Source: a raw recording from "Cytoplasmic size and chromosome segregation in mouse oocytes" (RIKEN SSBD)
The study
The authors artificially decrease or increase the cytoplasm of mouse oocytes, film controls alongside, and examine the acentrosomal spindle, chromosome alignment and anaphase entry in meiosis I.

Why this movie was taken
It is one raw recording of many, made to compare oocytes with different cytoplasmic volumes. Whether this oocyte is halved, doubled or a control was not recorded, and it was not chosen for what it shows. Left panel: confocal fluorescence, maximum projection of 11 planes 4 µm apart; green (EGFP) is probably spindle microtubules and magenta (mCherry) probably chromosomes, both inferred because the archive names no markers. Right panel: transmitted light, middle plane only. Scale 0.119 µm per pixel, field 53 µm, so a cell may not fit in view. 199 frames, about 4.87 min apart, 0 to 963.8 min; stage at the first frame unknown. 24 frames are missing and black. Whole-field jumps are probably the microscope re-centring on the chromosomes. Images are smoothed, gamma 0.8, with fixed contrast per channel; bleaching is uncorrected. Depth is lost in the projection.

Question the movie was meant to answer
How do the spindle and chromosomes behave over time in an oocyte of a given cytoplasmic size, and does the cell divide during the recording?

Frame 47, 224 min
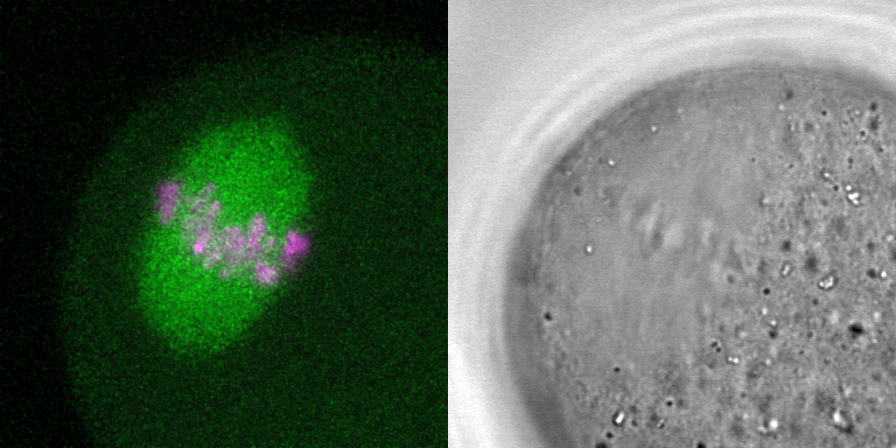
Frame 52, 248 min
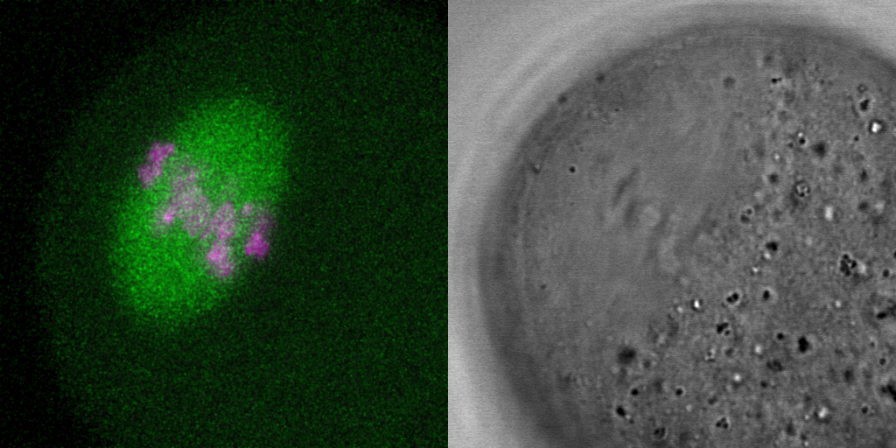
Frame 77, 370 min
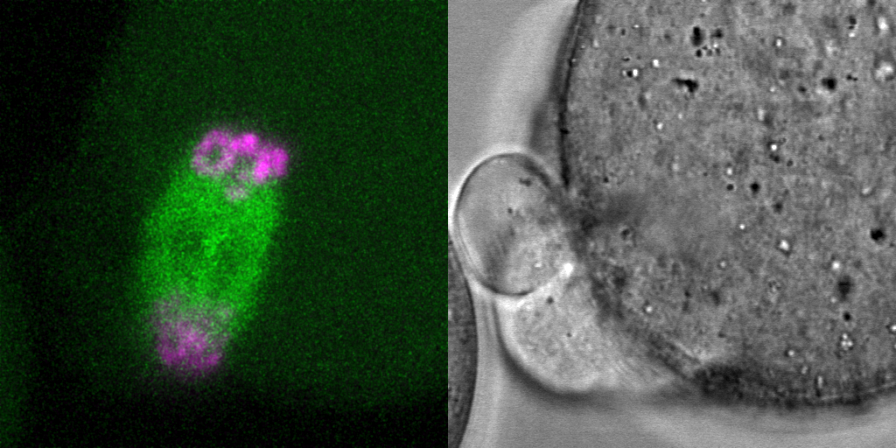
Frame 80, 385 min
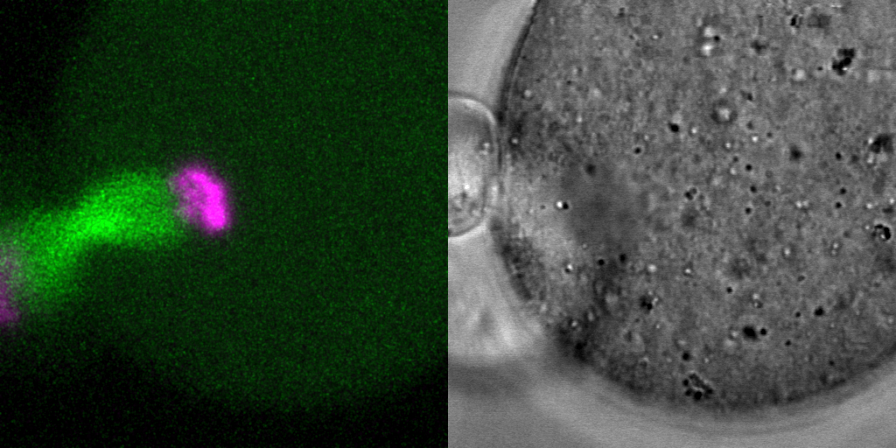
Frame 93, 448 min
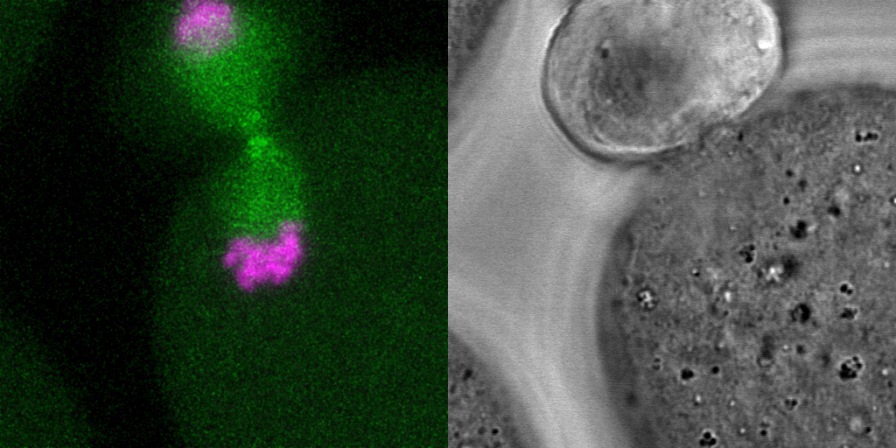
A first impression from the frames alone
A spindle lying side-on to the cortex enters anaphase I, then swings end-on and sends one homolog set outward. The homologs were joined at 350 min and about 20 µm apart at 360 min, with the spindle roughly parallel to the nearest cortex. The spindle then turned about 45 degrees relative to the cortex between 365 and 370 min and was end-on by 385 min. In mouse meiosis I the spindle usually reaches the cortex pole-first before division. Rotation after anaphase onset is described mainly for anaphase II. Inference: a parallel spindle with both chromosome sets near the cortex became unstable in meiosis I too, perhaps helped by small cytoplasm or a missed migration. The turn is seen only in projection.

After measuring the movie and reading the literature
Side-on egg spindle turns end-on during first division
In this mouse egg the spindle began separating chromosomes while lying along the cell edge, two bulges formed beside it, and within about 25 minutes it swung end-on and sent one chromosome set outward; published work already describes side-on or tilted first-division spindles that end in an unequal division.

The decisive test, a 3D angle, could not be run: only projections exist. A texture control for cell roll failed. Within those limits the observation holds in this oocyte, and a side-on start followed by a turn is seen in 2 of 4 oocytes.

For about two hours before division the spindle lay 64-89 degrees from the nearest-edge normal. One plate at frame 73 had become two sets 19.8 µm apart at frame 75, with the frame between missing. The membrane beside the midzone was then notched, and five minutes later two protrusions flanked the notch. The axis between the sets went from 84 degrees off a fitted cortex normal to 44, 20 and 7 by frame 80. The 41-degree step at 365-370 min exceeds all 29 pre-anaphase steps, maximum 14.7. The exact angle at frame 77 depends on method: the nearest-edge normal, misled by protrusions, gives 75, and the cleft direction 47.

Could the projection produce this? Partly. A depth tilt of up to about 43 degrees at frame 75 is not excluded, although the separation and equal brightness favour a nearly flat axis (inference). Roll is unlikely here, since the cleft moved 11 degrees while the axis turned 83 (landmarks by eye), but it is uncontrolled in the other movies.

Of three other movies, one repeats it (other2: 65-70 to 38-41 to 12 degrees), though its first step barely exceeds its own baseline. One is partial: oblique at onset, then side-on, then end-on. One cannot be read because the spindle points along depth. Two protrusions appear in 3 of 4 oocytes.

What drives the turn is untested; no actin, RhoA or Cdc42 is imaged, and Cdc42 seems dispensable for the first polar body (PMC3690527). Whether small cytoplasm matters is also untested, as treatments are unlabelled.

The phenomenon is known. The nearest paper opened reports untreated meiosis I spindles that enter anaphase non-perpendicular, furrow only nearby, and in 13 cases anchor one pole and divide unequally; it also cites, as a contested finding, a parallel meiosis I spindle rotating 90 degrees after anaphase (PMC6168559). Two protrusions with rotation are established for meiosis II (PMC8448345; PMC3179692). What may be left is the two-protrusion stage in meiosis I. An unused protrusion surviving as a small body is seen in only 1 of 4; in the main movie it cannot be followed. The source abstract does not mention rotation; the full paper was not read.

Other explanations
1. Change of view only (spindle already tilted toward a cortex above or below). About 10%. Against: separation at f75 close to that at f77, equal brightness of both sets at f75 (93/96), midzone notch in the mid-plane transmitted image. For: projection only; a tilt up to about 43 deg is not excluded; brightness is unequal by f78 (153/115).
2. Whole-cell roll or re-centring. About 5% in the main movie. Against: cleft moved 11 deg while the axis turned 83. For: texture control failed; landmarks are by eye; the cell does turn after f80. Not excluded in other2 and other4.
3. Size or manipulation effect on migration, added to the main account. Untestable here, about 30%. Against a need for it: untreated oocytes also show non-perpendicular anaphase I (PMC6168559).
4. Passive reorientation by bleb pressure instead of a spindle-cortex mechanism. About 15% as the force behind the same turn; this movie cannot separate it.

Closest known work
Nearest opened: PMC6168559. Meiosis I in untreated mouse oocytes: most start anaphase perpendicular, but non-perpendicular cortical spindles occur, furrow only at the near cortex (n=11), and when one pole became anchored after anaphase onset they protruded and divided asymmetrically (n=13; the Fig. 8f caption suggests this event). It cites earlier work (its ref. 16, Elbaz 2010, ECT2; not opened, not found) for a parallel meiosis I spindle rotating 90 deg after anaphase, but calls this contested. Same: orientation, near-side notch, outcome. Left as new: an angle-against-time trace and a two-protrusion stage in meiosis I, neither found in the passages I read (the paper says protrusion before spindle entry in MI was unknown).
PMC8448345 (opened at passages): meiosis II; ingression, two protrusions, rotation, one protrusion collapses. Same geometry, different division.
PMC3179692 (opened at passages): meiosis II; unilateral furrow and cap protrusion rotate the spindle.
PMC3690527 (opened at passages): Cdc42 cap in both divisions; first polar body possible without it.
PMC7341875 (opened at passages): anaphase I migration; no match on rotation.

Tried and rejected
Granule registration for roll: uninformative even before anaphase. Nearest-edge normal after protrusion: follows the protrusion and neck, giving 72-87 deg even when the spindle plainly passes out of the cell. Free-radius circle at f77-78: distorted, so landmarks were added. Two-cluster chromosome axis in metaphase splits the plate lengthwise; it also failed at f81, 82 and 86 when the outer set left the field. Baseline step sizes in other movies: the first attempt stopped with an error; the rerun gave other2 median 5.5, maximum 23.9 (n=34), other4 5.8, maximum 30.0 (n=42). other2's onset step of 28 deg (f126-127) is therefore only just above its own range. Oocyte size as treatment label: not used. Persistence of the bleb in main: not trackable.

